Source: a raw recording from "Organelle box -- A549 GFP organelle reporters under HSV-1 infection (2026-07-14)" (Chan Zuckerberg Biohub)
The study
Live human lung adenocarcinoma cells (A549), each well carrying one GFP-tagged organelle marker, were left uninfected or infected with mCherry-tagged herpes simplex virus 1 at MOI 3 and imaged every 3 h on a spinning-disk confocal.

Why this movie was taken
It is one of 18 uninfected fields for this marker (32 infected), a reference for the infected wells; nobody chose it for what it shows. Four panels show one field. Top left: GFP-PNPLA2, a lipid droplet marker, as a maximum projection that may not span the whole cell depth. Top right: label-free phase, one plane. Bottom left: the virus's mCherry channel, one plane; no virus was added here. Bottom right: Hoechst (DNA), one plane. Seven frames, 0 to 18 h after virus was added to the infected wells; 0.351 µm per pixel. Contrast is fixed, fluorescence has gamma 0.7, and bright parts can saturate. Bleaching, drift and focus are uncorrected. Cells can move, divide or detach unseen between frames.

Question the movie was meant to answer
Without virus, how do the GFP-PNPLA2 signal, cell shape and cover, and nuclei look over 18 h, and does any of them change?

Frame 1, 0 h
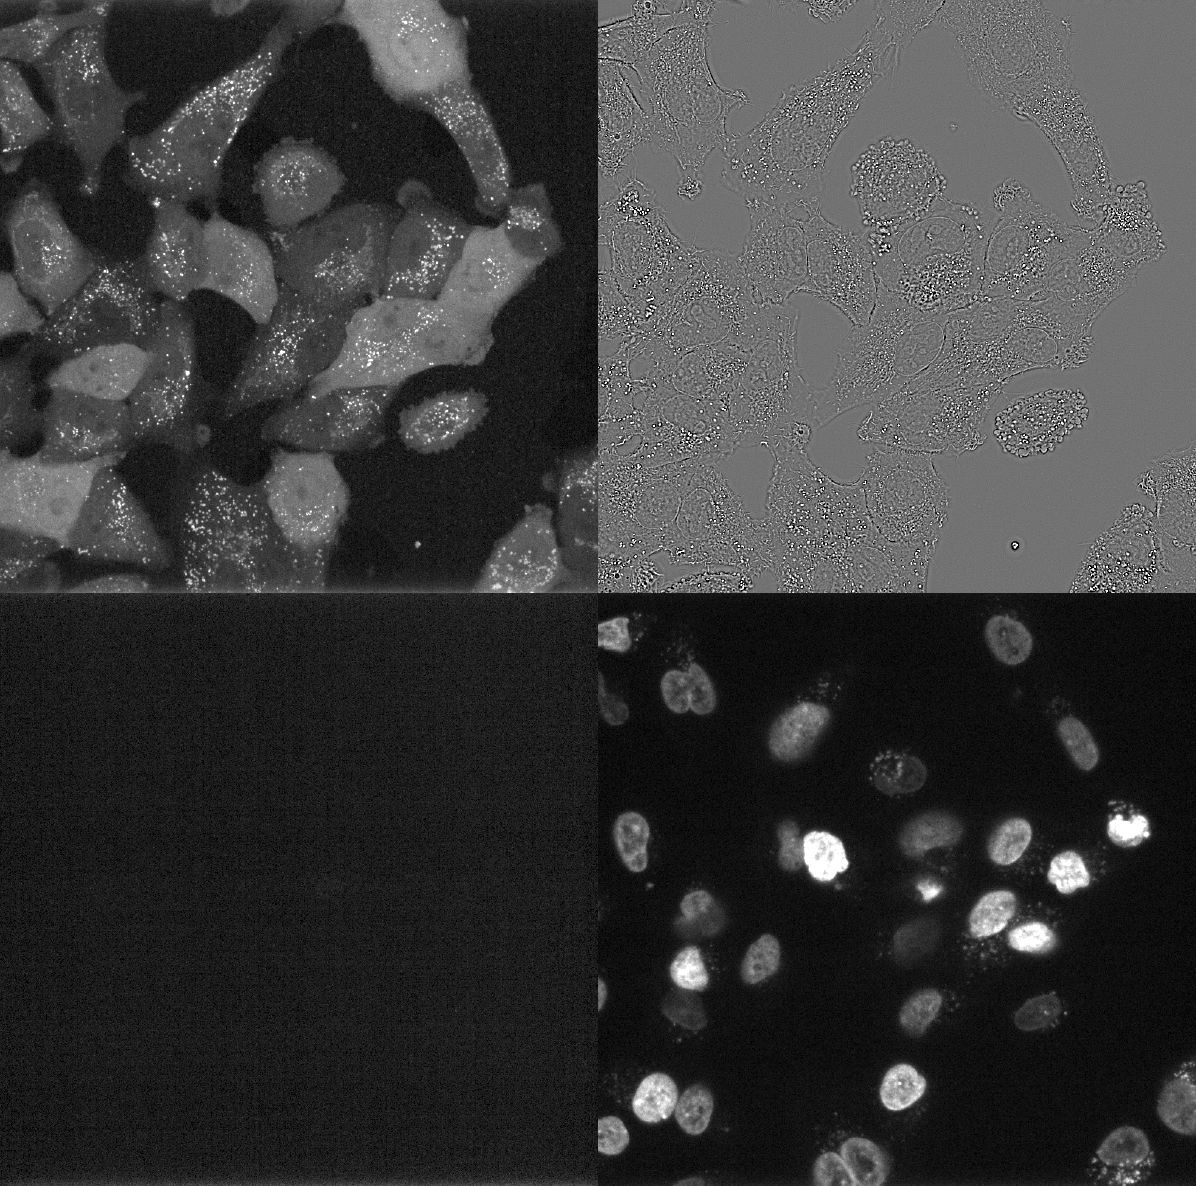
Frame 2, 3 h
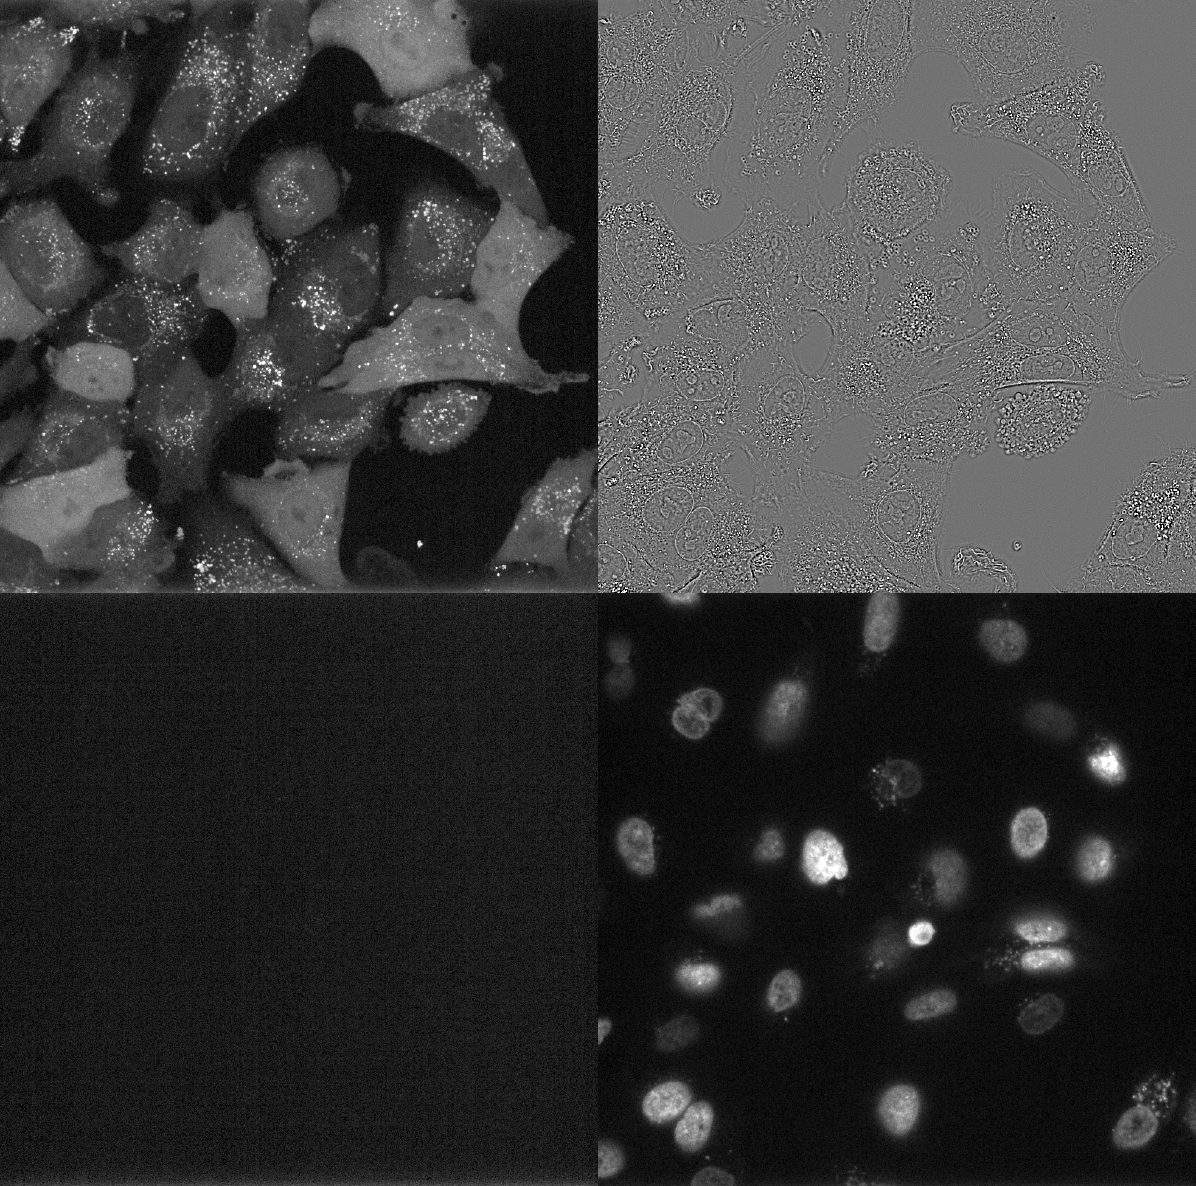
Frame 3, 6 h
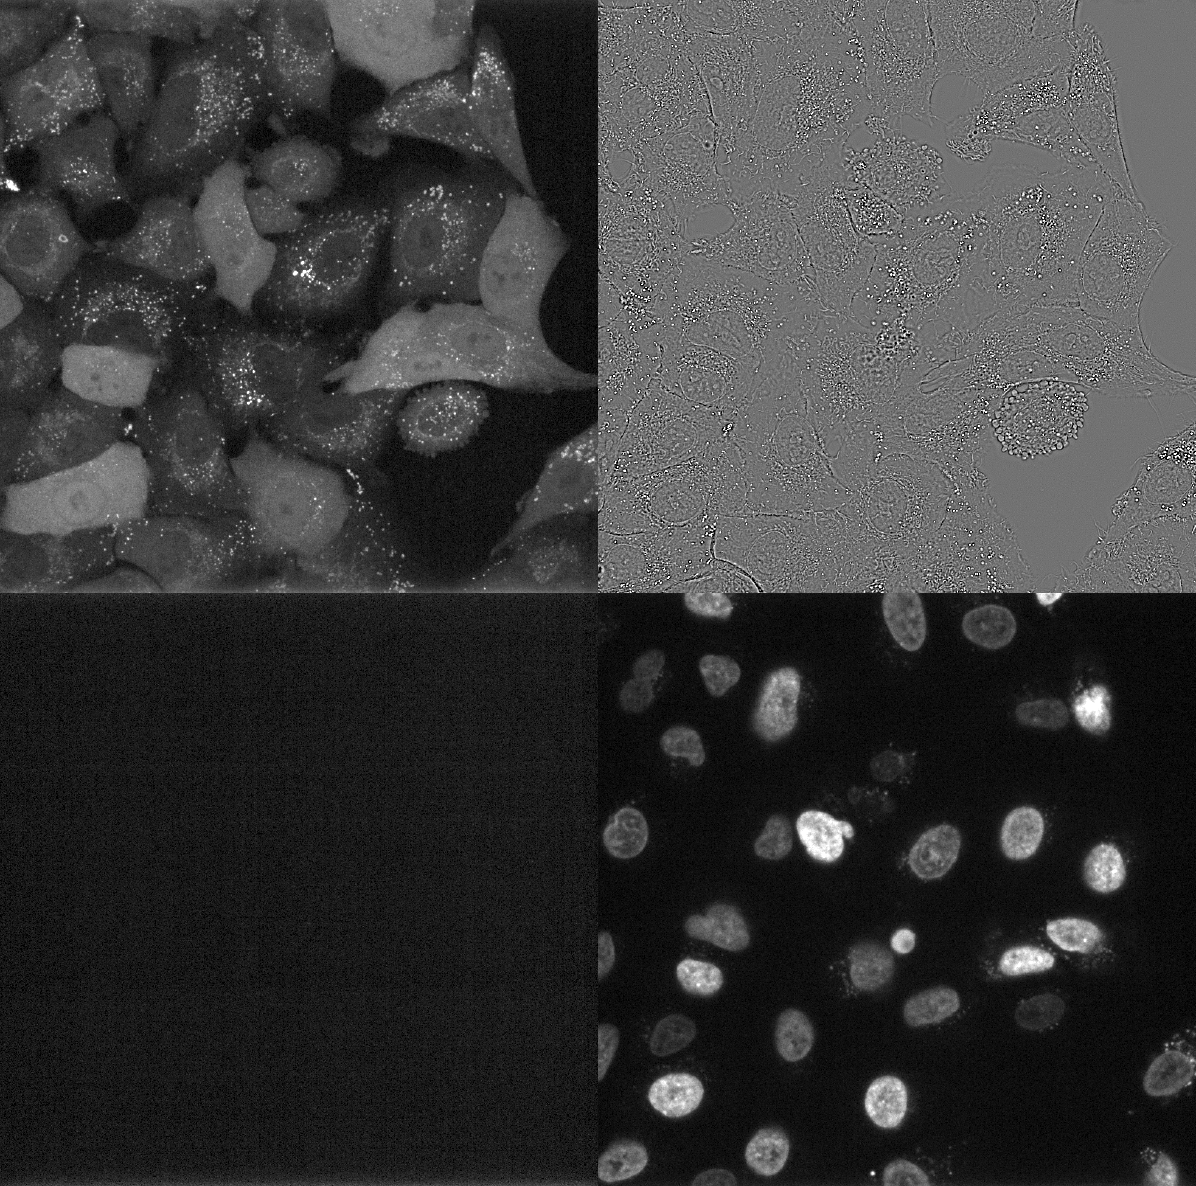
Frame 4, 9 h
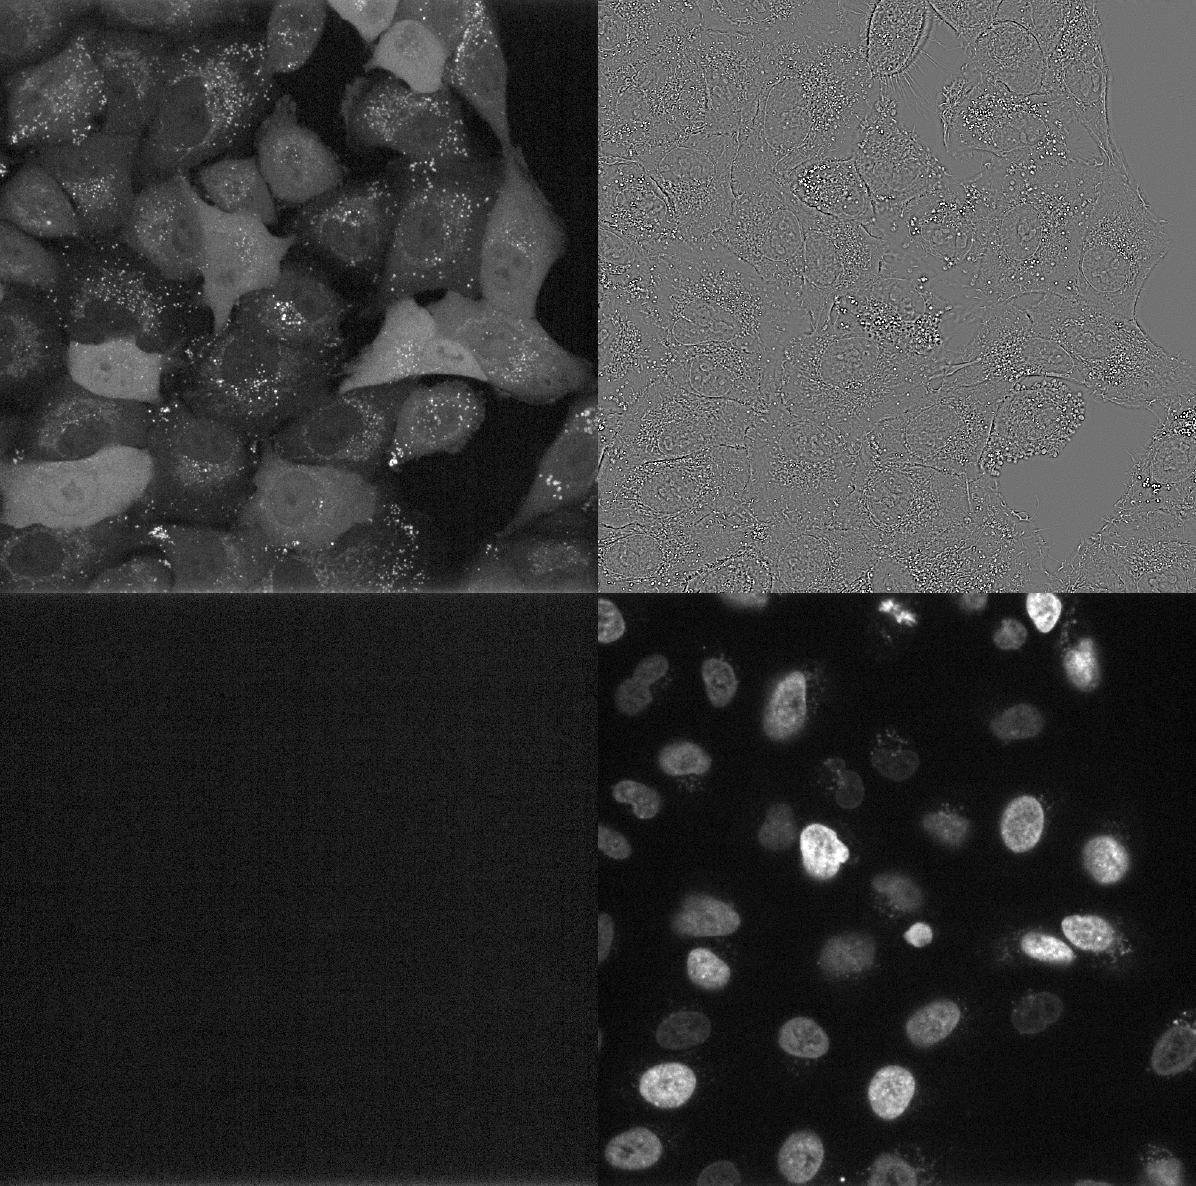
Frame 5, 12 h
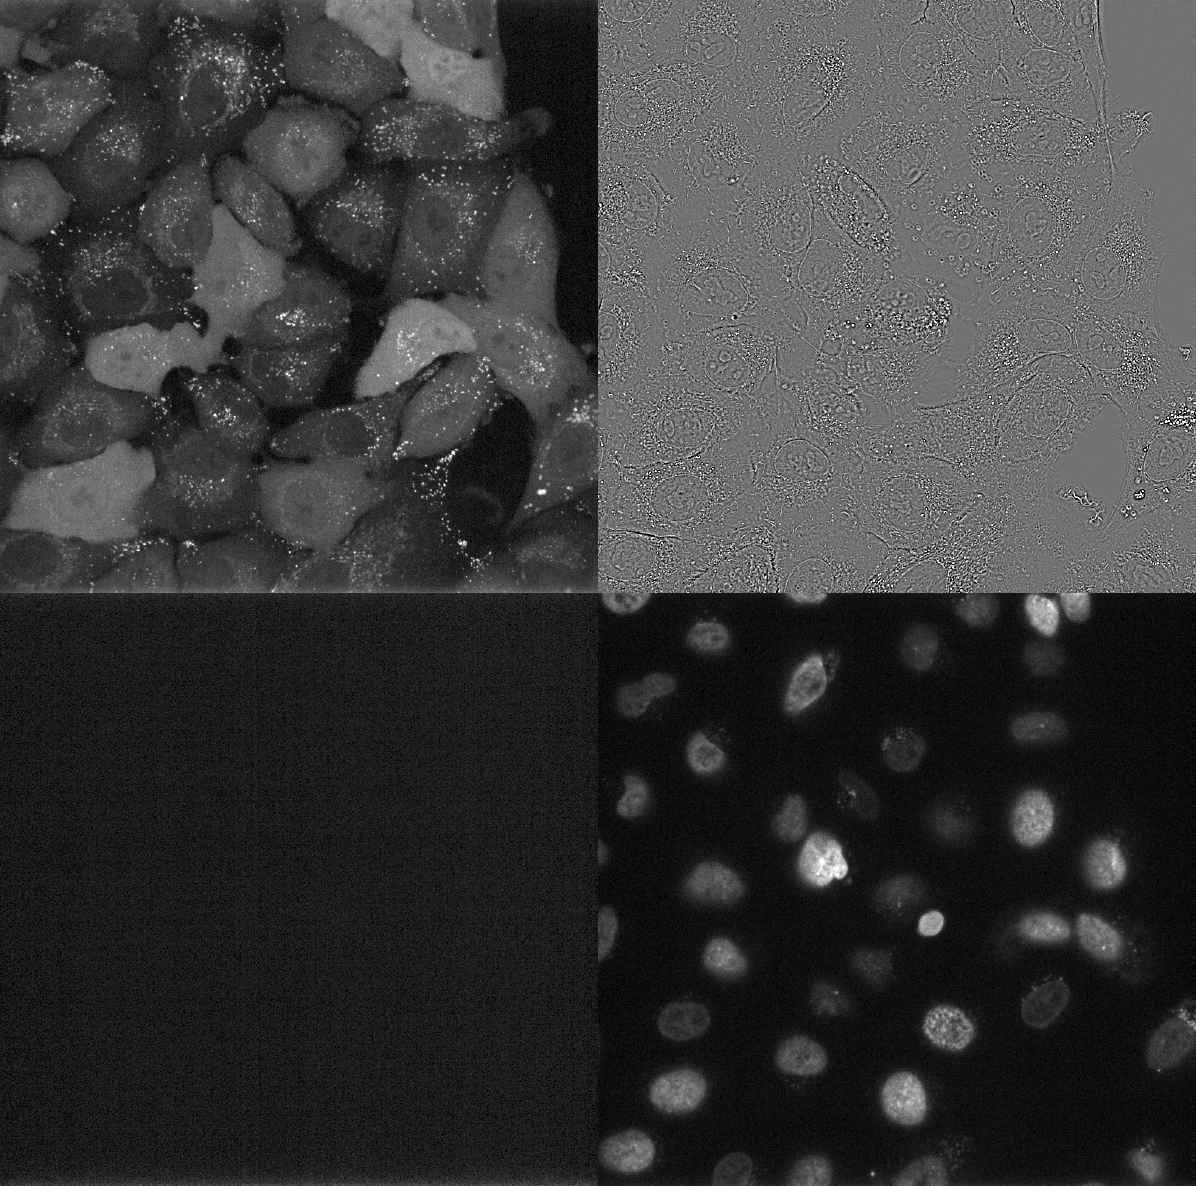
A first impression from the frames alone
A blebbed, poorly spread cell with a faint nucleus recovers, enters mitosis and yields two faint-nucleus daughters. Seen: the cell is contracted and blebbed at 0-9 h, elongated and smooth at 12 h, rounded with broken-up chromatin at 15 h, and replaced by two small, dim nuclei at 18 h. Its nucleus stays much fainter than those of its neighbours. Known: blebs also occur in healthy spreading cells, and some A549 cells stain weakly with Hoechst in a verapamil-sensitive way. Inference: blebbing did not block the cell cycle, and weak staining may be a trait passed through division. A single endpoint image could have scored this cell as dying. The daughters' dimness could also come from focus or early G1 state.

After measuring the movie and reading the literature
Blebbed, faintly stained cancer cell recovers and divides
One uninfected lung cancer cell, shrunken and covered in small bulges for about nine hours, smoothed out, divided and gave two daughters with faint nuclei like its own, so neither its shape nor its faint nucleus meant that it was dying.

No test of cause was possible: the record has single Hoechst slices and no caspase, efflux or DNA-content readout. What follows is one cell's history plus small, hand-picked comparisons.

In this uninfected field, one A549 cell beside a gap looks unwell at first. It is contracted and its rim carries bead-like bulges at 0-6 h, fewer at 9 h. At 12 h it is smooth and elongated, at 15 h round with broken-up chromatin, and at 18 h two spread cells abut there. Small steps and steady GFP make a swap unlikely. Recovery and division are confirmed, 1 of 1 cell followed.

Its nucleus is faint while sharp: 0.32-0.48 of the frame median at 0-12 h, daughters 0.41-0.42. At most one equally sharp nucleus was dimmer at each of those times; at 12 h only three could be compared and the ratio was a weak 0.85. Its mitotic chromatin is the dimmest of 18 entries, though stages are mixed and the nearest are only 1.2-1.3 times brighter. Focus or early G1 alone therefore does not explain the mother.

Is faintness passed on? Four of six divisions keep mother and daughters on one side of the median; two, with bright mothers, do not. GFP supports those contrary lineages, one of them clearly. Their daughters are blurred, so slice height may explain it, but blur also affects a family that agrees. Only two families have both daughters sharp. Undivided nuclei do keep their brightness order over 12 h (rho 0.68-0.84, 4 of 4 fields). Inheritance is compatible with the data but not shown.

The whole sequence was found in 0 of 3 other uninfected movies. A blebbed cell in field_A_5_7 also spread, did not divide and had a bright nucleus, so blebbing and faintness need not go together.

The most economical reading is a viable cell spreading slowly with non-apoptotic blebs, and with low dye uptake or strong efflux. Lower DNA content and brief sublethal apoptosis are not excluded.

Each part is familiar. A549 has a Hoechst-low population sensitive to verapamil, whose size changes in culture and whose clones regenerate both classes. Blebs occur in healthy interphase and dividing cells, and blebbed cells can recover and proliferate. The record reports none of this. I found no mother-to-daughter imaging of Hoechst level in A549, in a short search. For this one cell, a single image scored by blebs or Hoechst could have misled. H2B lineages with z-stacks and an efflux inhibitor would test the rest.

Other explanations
1. Different cell at 15 h: about 0.03. Small steps, steady GFP; 3 h gaps remain.
2. Focus or slice height as main cause: about 0.07. The mother is among the sharpest nuclei and still dim. Against me: a clear lineage in field_A_5_7 shows daughters turning dim and blurred after division, so daughter dimness alone is weak evidence.
3. Early G1: insufficient alone, since the mother was dim at 0-12 h and in mitosis; it may add to the daughters' dimness.
4. Lower DNA content: 0.15. Condensed figures differ 2.2-5.4-fold, more than usual ploidy range at the top end, but the nearest entries differ only 1.2-1.3-fold.
5. Anastasis (recovery from partial apoptosis): 0.05. Shrinkage and blebs fit; nucleus stays smooth and no inducer was used; no caspase readout.
6. Late spreading after a division just before 0 h: 0.1, untestable; a second mitosis by 15 h would be quick for A549 (established knowledge).
7. Shared cause of blebbing and dimness: not supported. Of three cells with a blebbed or ruffled rim at 0 h that I followed, two are dim (both main) and one is bright (field_A_5_7, 2.70-2.77 of median); checks.

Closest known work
Nearest: PMC5113006 (opened, passages). A549 Hoechst-low side population, 18-20% in expanded culture and 2% after passage, correlated with ABCG2; single-cell clones re-establish both classes, so it says the phenotype is not strictly inherited. Same: cell line, dye, low staining in living cells. Different: flow cytometry and modelling; no mother-to-daughter imaging in the passages read. Left as new here: one imaged blebbed, dim cell that divides.
PMC6000669 (opened, passages): A549 side population 5.93%, 0.32% with verapamil; these cells proliferate. No live lineage.
PMC10778383 (opened, passages): non-apoptotic blebbing in interphase and mitotic HT1080 cells and fibroblasts; cites blebs in cell spreading (Erickson and Trinkaus 1976).
PMC5655817 (opened, passages): anastasis review; cells that shrink and bleb after an apoptotic stimulus can recover and proliferate. Induced and caspase-positive, unlike here.
Abstracts only, not opened: PMC6391022 (blebs in migrating, spreading, dividing and apoptotic cells), PMC4807848 (surplus surface stored in bleb-like protrusions), PMC2234429 (A549 side population).

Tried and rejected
Rejected: defocus as the cause of the mother's dimness; early G1 alone; mistaken identity; a bleb-dimness link.
Corrected on recheck: I had called the field_A_5_7 dim family in focus; its daughters' sharpness ranks are 0.46 and 0.37. I had called one contrary lineage loosely linked; GFP shows it is clear. One mitotic entry was contaminated in a check.
Against or weak: 2 of 6 divisions cross the median; 12 h sharp-only ratio 0.85 (n=3); full-length tracks gave rho 0.89, 0.70 and 0.43 with 6, 5 and 7 tracks, better populated at 12 h lag in a check.
Artefacts: GFP is a maximum projection, so overlying cells could alter the outline, but the beads are in the single-plane phase panel. Hoechst is one slice, so section height could lower a nucleus; sharpness matching reduces but does not remove this. Frame-median Hoechst fell from 0.209 to 0.114, hence within-frame ratios. The dim nuclei are not saturated, and no averaging was used. Entries and divisions were hand-picked excerpts.

